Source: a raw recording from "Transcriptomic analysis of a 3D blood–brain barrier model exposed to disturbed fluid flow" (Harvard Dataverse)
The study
The authors build a bifurcating channel lined with human brain endothelial cells (hCMEC/D3), surrounded by smooth muscle cells and astrocytes in collagen-based hydrogel, and test how flow pattern and lumican, a matrix proteoglycan, affect the endothelium and its barrier.

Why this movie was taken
It is one of a set of permeability recordings of vessels with endothelial lumican knockdown, with or without lumican added to the gel. From the file name, this one is lumican siRNA with 10 µg/mL lumican in the surrounding gel. The assay is inferred: after 24 h of flow, the live vessel is perfused with 4 kDa FITC-dextran at 10 µL/min. Grey is widefield dextran fluorescence, not an optical section; cells are unlabelled. Nominal lumen diameter is 944 µm. Stage position 1 of 2; flow region, flow direction and the delay after dye perfusion began are unknown. 21 frames, about 30 s apart, 0 to 599 s; exposure 3 s; 4.88 µm per pixel, field 3.3 mm. Fixed contrast, gamma 0.8, binned 3x3; brightness is not comparable between movies. Not registered, so whole-field shifts are likely device or stage movement.

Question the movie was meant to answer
How does dextran fluorescence inside and outside the vessel lumen change over about 10 min of perfusion, if at all?

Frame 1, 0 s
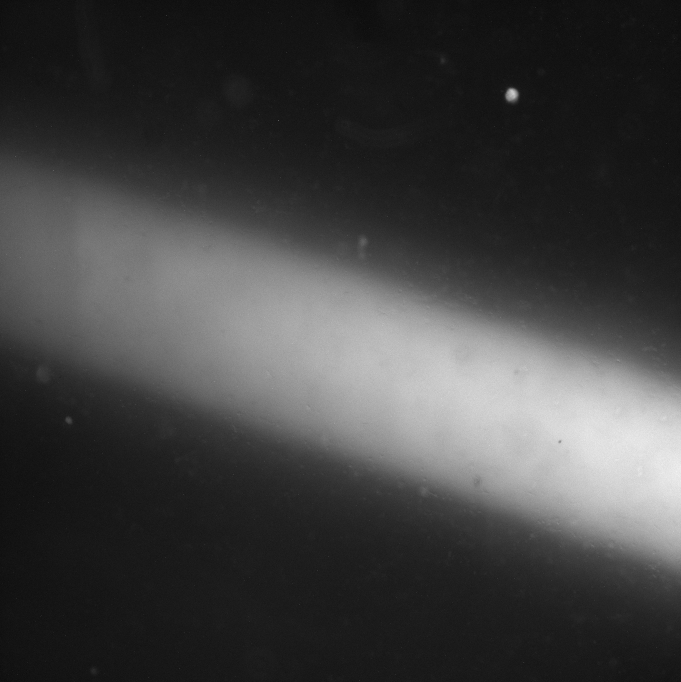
The vessel is a channel through collagen-based hydrogel, lined by human brain endothelial cells, with smooth muscle cells and astrocytes in the surrounding gel. In a brain endothelium, tight junctions seal the gaps between neighbouring cells, so small hydrophilic solutes cross slowly. The tracer, apparently 4 kDa dextran, is small enough to use those gaps, and its spread into the gel would report how well they are sealed. Here the endothelium has lumican knocked down while the gel supplies lumican from outside, so the recording asks how this barrier performs when the proteoglycan comes from the matrix rather than from the endothelial cells.

At this moment the lumen already holds dextran across a width close to the nominal diameter, while the gel farther away is much darker. The tracer signal falls along the vessel axis, perhaps because dye is still mixing with or replacing clear medium, though uneven illumination or a tilted vessel could also produce this. The dim fringe beside each wall may include dextran that has already crossed, but a round lumen and out-of-focus light would blur the edge anyway. One frame cannot measure leak; growth of that fringe relative to the lumen signal would be the evidence.

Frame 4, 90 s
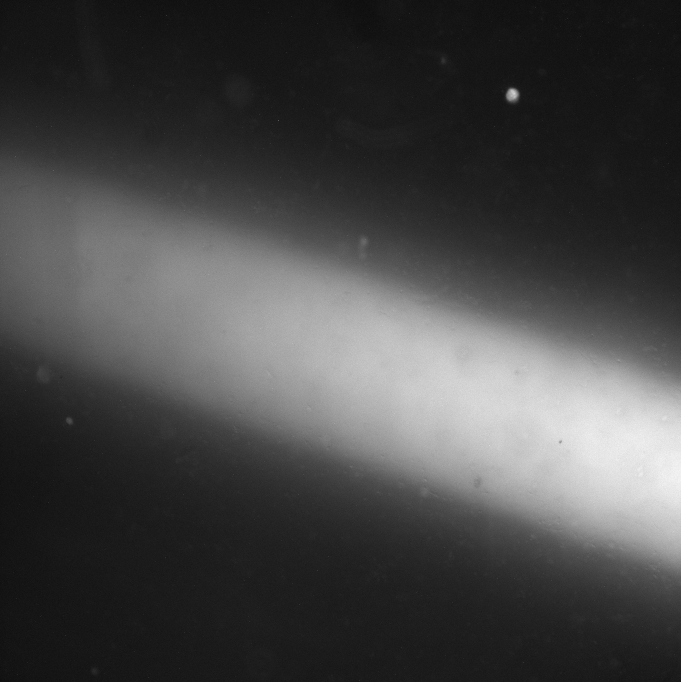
Dextran is probably passing from the lumen through the endothelium and diffusing into the collagen gel. Over these 90 s the fringe beside the vessel widens and brightens gradually along its length, more clearly along one wall, while the wall itself stays in place. A 4 kDa dextran in a loose gel should diffuse very roughly 100–150 µm in this time, so the spread is plausible. It is broad, with no discrete plume, which fits passage through many cell junctions better than one large tear, though blur could hide small gaps.

The lumen signal also rises slightly, so some of the fringe's gain may be scattered lumen light; widefield imaging also adds dextran in gel above and below the vessel.

The lengthwise gradient persists. At 10 µL/min, perfusate should cross this field in about 15–30 s, even if flow is split between branches, so uneven illumination or tilt now seems likelier than the incomplete filling I suggested earlier.

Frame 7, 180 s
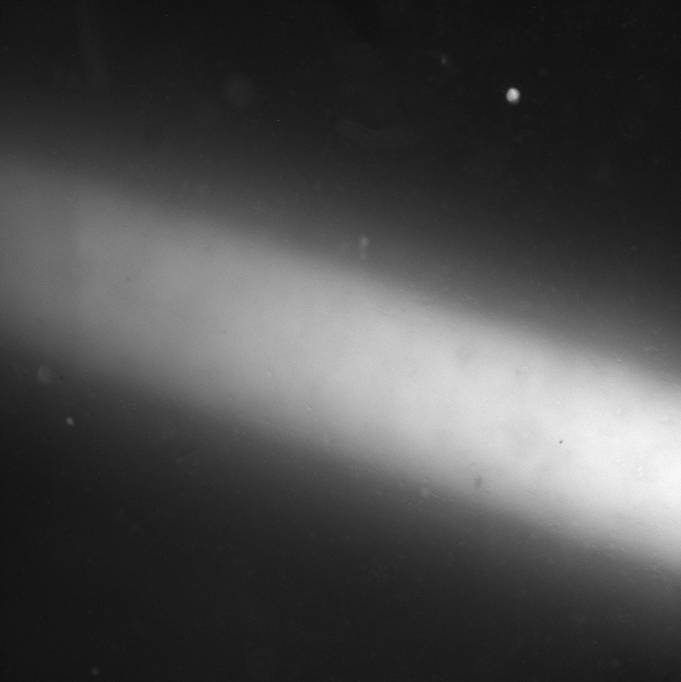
Dextran keeps accumulating in the gel on both sides of the vessel, most likely because flow renews the tracer in the lumen and so maintains the concentration difference across the endothelium. The gel beside each wall brightens steadily, and the band spreads farther outward. The side that lagged earlier now gains about as fast as the other. Part of its lag probably came from the supply: the half of the lumen next to that wall held about 10% less signal than the other half, and that deficit shrinks to roughly 7% here, mostly in one step between 120 and 150 s, as if a dye-poorer layer of perfusate were being replaced. The lumen as a whole rises only about 4% over the interval, so extra scattered lumen light is now a weaker explanation and real entry into the gel a stronger one.

Fixed specks near the wall hold their positions, so the vessel has not visibly widened. There is still no local jet, which favours leak spread over much of the lining, through junctions or many small defects. Pressure-driven seepage could add to diffusion. The remaining drop in signal at the wall does not prove a tight barrier, because the lumen's greater depth of dye produces one too. Without a control vessel, the role of lumican cannot be judged.

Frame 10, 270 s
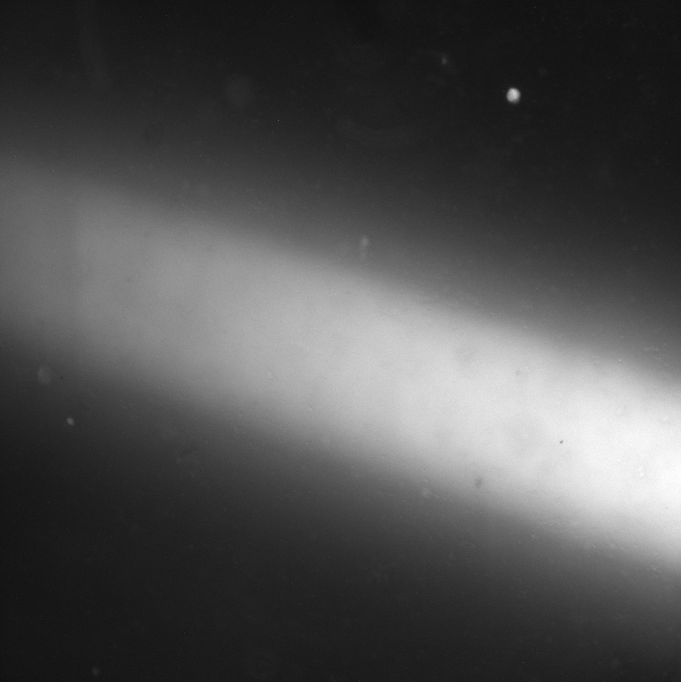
The endothelium is still letting dextran into the gel, with no sign that it reseals or suddenly fails. Over these 90 s the gel beside both walls gains about as much signal as in the previous 90 s, and the side that lagged at first now keeps pace with the other. Inside the lumen the dimmer half evens up further, chiefly between 210 and 240 s, so the two walls now face more similar supplies of tracer. The change in the gel is gradual and extends along the vessel without a local plume, so it still fits many distributed leak paths.

Diffusion alone would slow the tracer's outer reach, because diffusion distance grows with the square root of time: roughly 40–60 µm is expected over this interval. A fixed brightness level moves outward by about 50–100 µm instead, but such a level advances as the gel fills as well as when tracer spreads, so it does not separate diffusion from seepage. Total entry shows no decline, which suggests that the concentration difference driving it has not yet fallen much.

The lumen signal also rises by about 3%. If perfusion holds luminal dextran constant, some of that gain probably comes from dextran entering gel above and below the vessel, so the lumen is an imperfect reference for calculating permeability.

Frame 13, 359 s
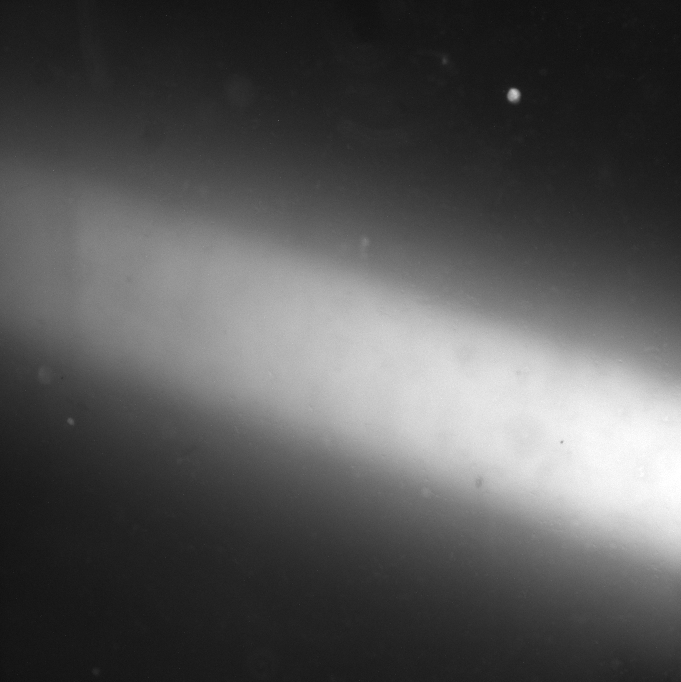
The endothelium keeps passing dextran into the gel, and the leak still looks gradual and distributed. The gel on both sides gains as much signal in these 90 s as in the previous 90 s, while the wall stays in place and no jet or abrupt step appears. Relative to the lumen beside it, the gel gains at nearly the same rate at the dim end, the middle and the bright end of the vessel, which argues against one dominant defect.

The fringe's growth reflects two resistances in series: the endothelium limits entry, and the gel limits spread. As a rough guide, a tight lining with a permeability near 10⁻⁶ cm/s would bring gel at the wall to only about 2% of the luminal concentration in six minutes, against about 20% at 10⁻⁵ cm/s. The standard calculation, the rate of total signal gain divided by the starting vessel signal and scaled by vessel diameter (PMC6764995), gives an apparent value of about 3 × 10⁻⁵ cm/s. Out-of-focus light, seepage and the unknown perfusion delay leave its accuracy uncertain, but it points to a leaky lining; a static-gel chip lined with the same cell line gave 1.5 × 10⁻⁵ cm/s for larger, 10 kDa dextran (PMC6584314).

No new cell-sized bright spots appear in the gel, so smooth muscle cells and astrocytes are not visibly concentrating the tracer; it probably stays mainly in fluid between collagen fibres. The brightest part of the lumen is just reaching the display ceiling, so further gains there could be hidden.

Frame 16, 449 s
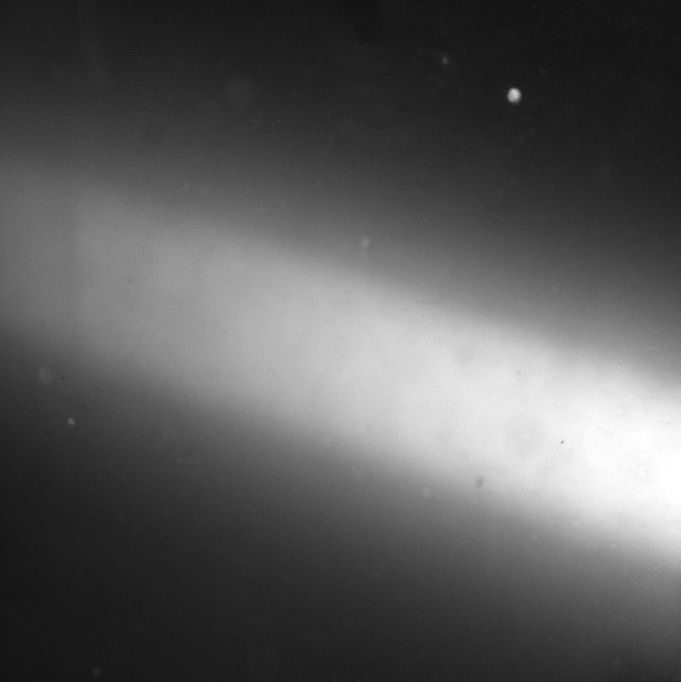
The endothelium is still letting dextran through at an undiminished rate, with no sign of resealing or a new breach. Both gel bands gain about as much as in each earlier 90 s, and more than before at 400 µm and beyond from the wall, so their outer slopes become shallower and the lumen stands out less from its surroundings. A falling concentration difference would slow entry, so the lining's supply and its resistance probably both remain close to constant.

The speed argues for a route between cells or through small defects, since vesicular transcytosis is considerably limited in brain endothelium (PMC2730006). hCMEC/D3 layers are also known to form looser junctions than brain capillaries in vivo, with markedly less of the junction protein claudin-5 (PMC7449095), so some leak could occur without lumican knockdown.

Only a small patch at the bright end of the lumen is at the display ceiling, so the loss of contrast along most of the vessel comes from the gel filling rather than from clipping.

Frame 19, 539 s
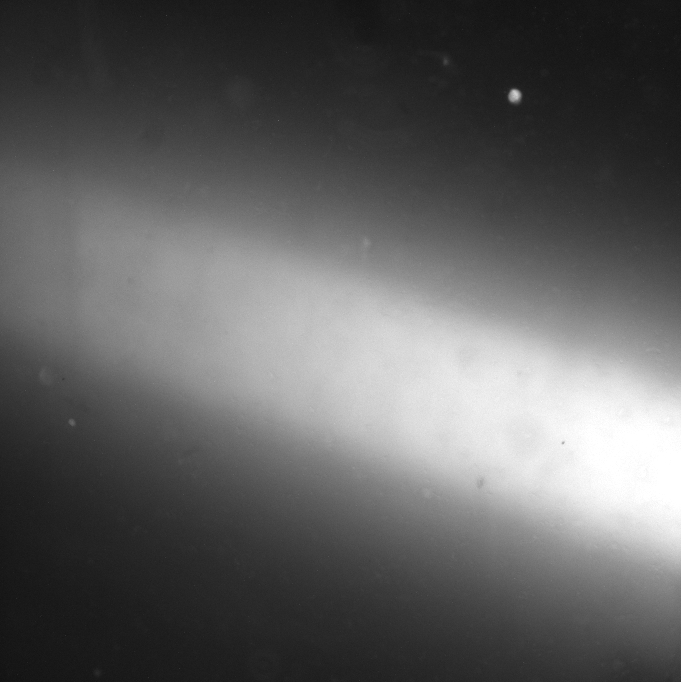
The endothelium remains leaky and shows no change of behaviour: dextran continues to accumulate outside the lumen as fast as in the earlier intervals, close to linearly with time. The gel near both walls gains as much as before, and gel several hundred micrometres out gains faster than it did at the start, as expected when tracer that has already entered moves outward. No plume appears. Toward the dimmer end of the vessel, where the lumen is not clipped, the boundary also fades, so the loss of contrast there is not a display-ceiling effect and supports real filling of the gel, though dye above and below the vessel still contributes.

This steadiness suggests the recording samples a barrier state set earlier. Lumican is known to bind collagen fibrils, and in fibroblasts it acts through integrin α2 (PMC3694137); any effect on endothelial junctions probably developed during the preceding culture and flow, rather than during these minutes. The gel has no blood-like clearance beyond the vessel itself, so tracer that enters it can build up even if the endothelial permeability stays constant.

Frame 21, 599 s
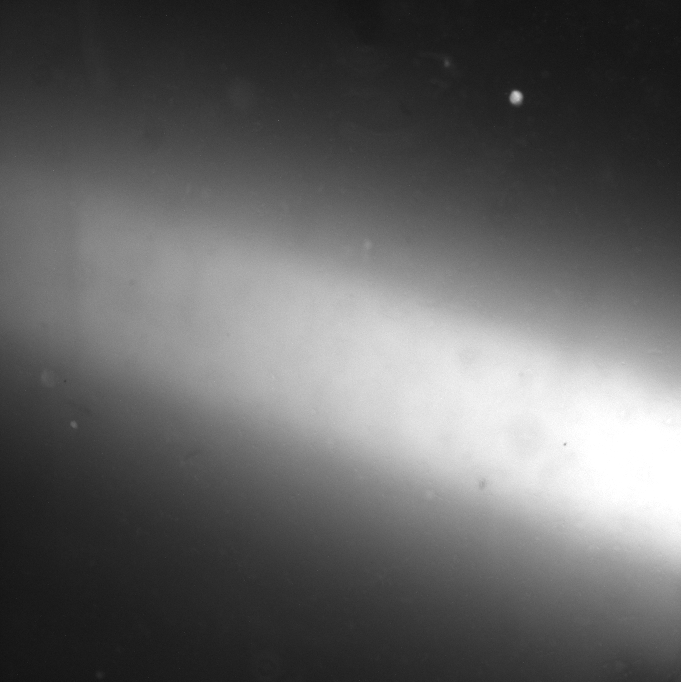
The endothelium still holds its leaky but steady state: over this last minute the gel beside both walls gains dextran at the same rate as before, without a plume or abrupt failure. Fixed specks on both sides of the vessel shift together by about 11 µm, faster than earlier, so movement of the device or stage accounts for part of the change at the wall, and neither dilation nor cell migration is needed to explain it.

Over the whole ten minutes, gel about 80–230 µm from the walls rose to roughly 2.5–3.5 times its starting signal, while the lumen rose by only about 21%, to a similar degree along its length. The gain was strongest just outside the two walls and weakest over the lumen's middle, the pattern expected from a sleeve of tracer forming around the vessel rather than from a brighter lumen. The wall opposite the lagging side keeps the broader fringe at the dim end. Its half of the lumen also carried more dye early on, so an unequal supply may explain part of the difference, as could vessel tilt, dye in a nearby branch or a leakier lining there. Whether matrix lumican partly restored this barrier needs matched knockdown and control vessels.

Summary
Human brain endothelial cells line a channel through collagen gel, and their junctions should slow a small tracer such as 4 kDa dextran. Perfusion supplies the lumen with dextran, and whatever crosses spreads into a gel that lacks blood-like clearance. At 0 s the lumen already held tracer, slightly less of it along one side; the gel was mostly dark, with a fringe that was wider along the better-supplied wall. By 180 s dextran signal had built up outside both walls, and the side that lagged at first was gaining about as fast as the other. From then to 599 s the gel filled at a nearly constant rate, and the vessel boundary became a long, shallow slope. Gel about 80–230 µm from the walls ended at roughly 2.5–3.5 times its starting signal, against a rise of about 21% in the lumen. No plume, sudden failure or resealing appeared, and entry relative to the lumen was even along the vessel, so the endothelium probably leaked through many junctions or small defects in a steady state set before recording. Diffusion explains much of the spread, but the farthest gain is somewhat greater than the free-solution diffusion coefficient of this dextran (about 135 µm²/s, PMC3842966) predicts in a simple model, so seepage or out-of-focus light may add to it. Fixed specks drifted by about 25 µm, almost together, so the vessel did not measurably widen.

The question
Dextran fluorescence outside the lumen rises and spreads on both sides, near-linearly in time; compare 0, 180, 359 and 599 s. The initially lagging side gained more slowly only in the first 90 s. Inside, signal rises by about 21%, and clipping hides later gains only in a small patch at the bright end, about 1.4% of the field by the end. The movie answers the qualitative question clearly: tracer very probably enters the gel. An apparent permeability of about 3 × 10⁻⁵ cm/s follows from the rate of total signal gain, but widefield light mixes lumen, blur and dye above or below the vessel, possible seepage is included, and the perfusion delay is unknown. It cannot show what lumican knockdown or added lumican did: a knockdown vessel without added lumican also fills the gel along both walls, and brightness and dye timing are not matched between recordings.

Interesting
1. One side of the lumen started with about 10% less signal than the other and evened up, partly in steps, by about 270 s, and gel beside it lagged at first. A dye-poorer layer of laminar flow was probably being replaced, so local supply as well as the lining shaped early entry. The opposite wall still kept the broader fringe at the dim end, where its boundary softened. Confidence is moderate for the uneven lumen and low for a leakier wall, since tilt or a neighbouring branch could mimic that. Confocal dextran imaging from before dye arrival, followed by junction staining of both walls, would test it.

2. The tracer slopes outward without a visible second step in the gel, and entry here is even along the vessel, whereas at the second position of the same recording it is patchier beside the bifurcation. Smooth muscle cells and astrocytes may therefore form no continuous outer barrier here. Confidence is low to moderate, because blur could hide a step. Photobleaching recovery in gels with and without these cells, plus cell labelling, would test it.

3. A compact body roughly 50 µm across is bright in dark gel at 0 s and keeps nearly the same contrast throughout, so it does not visibly take up more tracer. It might be a cell cluster or dead cells that took up dye earlier, or simply autofluorescent debris. Confidence in any identity is very low. Imaging before dye, with nuclear and viability stains, would separate these.

